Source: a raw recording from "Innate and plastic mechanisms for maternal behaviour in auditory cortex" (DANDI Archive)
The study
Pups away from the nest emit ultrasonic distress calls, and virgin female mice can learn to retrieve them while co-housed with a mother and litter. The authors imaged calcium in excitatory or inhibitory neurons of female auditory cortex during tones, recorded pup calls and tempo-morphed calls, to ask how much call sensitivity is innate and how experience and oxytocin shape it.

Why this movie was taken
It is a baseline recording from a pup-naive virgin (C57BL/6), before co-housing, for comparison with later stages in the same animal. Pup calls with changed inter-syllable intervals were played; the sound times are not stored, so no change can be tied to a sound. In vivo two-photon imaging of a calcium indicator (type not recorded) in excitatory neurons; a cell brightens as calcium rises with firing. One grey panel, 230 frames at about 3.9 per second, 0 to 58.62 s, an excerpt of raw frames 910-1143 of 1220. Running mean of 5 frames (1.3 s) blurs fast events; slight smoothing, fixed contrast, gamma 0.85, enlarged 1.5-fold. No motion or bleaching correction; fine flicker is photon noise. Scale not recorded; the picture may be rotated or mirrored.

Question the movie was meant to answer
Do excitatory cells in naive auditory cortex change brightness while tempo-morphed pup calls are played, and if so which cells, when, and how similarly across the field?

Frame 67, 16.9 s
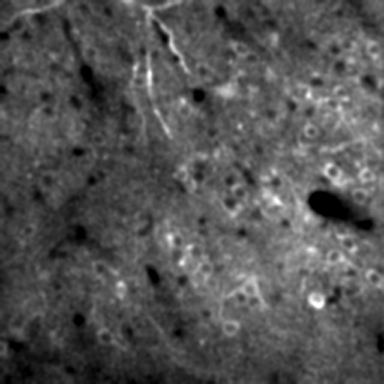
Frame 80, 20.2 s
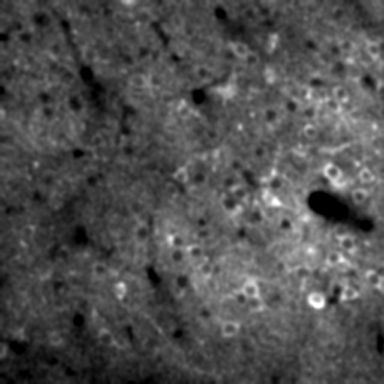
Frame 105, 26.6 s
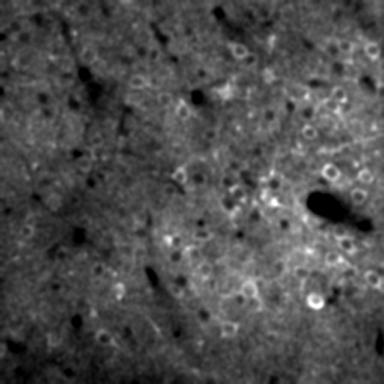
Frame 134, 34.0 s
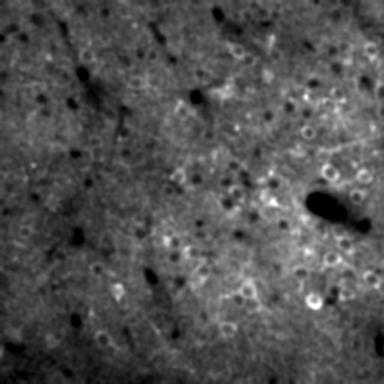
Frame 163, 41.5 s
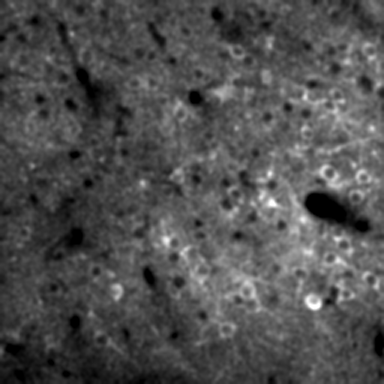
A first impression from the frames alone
One dendritic arbor lights up twice, each time as the brain settles after a bout of motion. Frames: branches along the same course light together at about 16.1-18.4 s and again from 57.9 s to the end, and are dark in between. Each onset falls as rings regain focus after several unsettled seconds. The first fade occurs while the rings around the large vessel hold still. The large vessel sits at much the same place at 0.0 s and around 20-25 s without the arbor being lit, so depth alone is a poor explanation. Knowledge: shared calcium rises across branches fit back-propagating spikes or dendritic calcium spikes, and arousal and movement modulate auditory cortex. Inference: one neuron may be driven as movement ends, or by whatever caused the movement. Two coincidences are few.

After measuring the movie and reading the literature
One neuron's branches flash together, unrelated to brain movement
A set of fine nerve-cell branches in a mouse's hearing cortex lit up together twice as the imaged brain settled after moving, but in a second recording the same branches lit seven times and never as a bout of movement ended, so a link to movement ending is not supported.

The decisive tests of cause cannot be run: there is no body video, pupil trace, sound timing or z-stack. The one test of the motion-offset idea that could be run went against it.

What is seen: thin branches converging on the top edge of the field brighten together. The first event rises at about 16.4 s and is near rest by 19-20 s; the second starts at about 57.9 s and is still rising when the clip ends. In the first, eight of nine segments reach half-rise within 0.12 s, less than a frame; a ninth, at the frame edge, is later and slower, as a soma or thick trunk might be. That assignment is inference.

The same mouse and field appear in rec_15980851, registered to the main movie with r=0.98. There the arbor crosses threshold seven times, and all seven resemble the main event's map (r 0.24-0.74) more than any of 165 dark windows does (maximum 0.056). The branches are thus a stable structure that is repeatedly active. Timing among segments is looser there, with some pairs poorly correlated, so a single parent cell is likely rather than shown.

Could focus be revealing permanently bright branches? Comparing separate events, so that no frames are shared, lit frames in rec_15980851 are no more alike in the remaining tissue than lit and dark frames are. In main, one direction agrees (108 of 197 dark frames at least as similar) and the other leans towards depth (3 of 197). The fade during stillness also speaks against focus. Depth is unlikely but not wholly closed in main.

Timing: both main onsets come as imaging settles. In rec_15980851 none of seven does: two precede the one long motion bout, one comes at its start, two lie within it and two follow by over seven seconds (seen). Pooled, 2 of 9 fall within 1.5 s of a settling time, against one expected (p=0.27). Few bouts and motion-hidden events leave a weak link possible.

Processing: the running mean (5 frames in main, 3 in rec_15980851) smooths events and moves onsets by up to 0.5 s, and the excerpt cuts the second event short. There is no projection. None of these can draw a branching pattern that recurs in two files, but they limit any claim about order among branches.

Near-synchronous transients across dendrites are known in awake cortex (PMC6974354, r=0.92) and auditory-cortex dendrites have been imaged (PMC9233502). The source paper could not be read. The finding is real calcium activity of an ordinary kind, in one arbor of one mouse, with its proposed timing unsupported.

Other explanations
(1) Depth or focus brings always-bright dendrites into view: about 4%. Against: in rec_15980851 many dark frames resemble lit ones as much as other lit frames do, and the first fade comes as displacement stops. For: one direction in main, 3 of 197. Motion can also hide events, as arbor contrast falls below baseline then. (2) Link to movement or arousal in some states: about 12%; two coincidences in main, none of seven at an offset elsewhere; one of seven begins near the bout's start. (3) Sound-driven events: calls were playing but times are missing; untestable, perhaps 30% for at least some events, compatible with the best explanation. (4) Several neurons or axons active together: about 10%; looser segment timing in rec_15980851 leaves it open. (5) Local dendritic spikes without somatic firing: unresolved. (6) Display, saturation or splice: about 1%; 0.026% of pixels at ceiling, rise confined to branches, event seen in two files.

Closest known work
Nearest: PMC6974354 (opened at passages): awake mouse V1 layer 5 apical tufts, sibling branches r=0.92, about 3% branch-specific events; locomotion and visual stimulation raise activity without changing coupling. Same: near-synchronous transients across an arbor in awake cortex. Differs: V1, sparse label, identified cells, 120 Hz, treadmill record. PMC9233502 (opened at passages): auditory cortex L2/3 tuft and basal dendrite calcium, anaesthetised, fear learning; same area and method, but identified dendrites, known sounds, no movement. PMC10499203 (opened at passages; abstract): auditory cortex activity on average suppressed in locomotion; population, no single arbor. PMC11677229 (abstract only): tuft-wide calcium spikes in barrel cortex. Left as new: only the possible motion-offset timing, which did not replicate.

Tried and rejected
Automatic bouts (speed over 0.35 or similarity under 0.87) treat the end of main as motion, giving 1 of 9 onsets near offset, p=0.49; redone with hand-set settling times in the claim's favour, p=0.27. Whole-frame correlation in rec_15980851 was pulled down by bright cells; a clipped version replaced it. My first depth test (0.98 against 0.89) was not fair, because lit frames shared noise with their own template; it was replaced by the cross-event test. My first view that the 43.3 s crossing might be motion residue (r=0.12) used frames after its peak; at the peak r=0.25, above all controls. Arbor search in rec_15980855: 0.277 at frames 181-186 but 0.267 at unrelated frames 208-213, while the same search finds known events in rec_15980851 at 0.56-0.74; no claim. A search for movement-offset dendritic activity found no direct precedent.

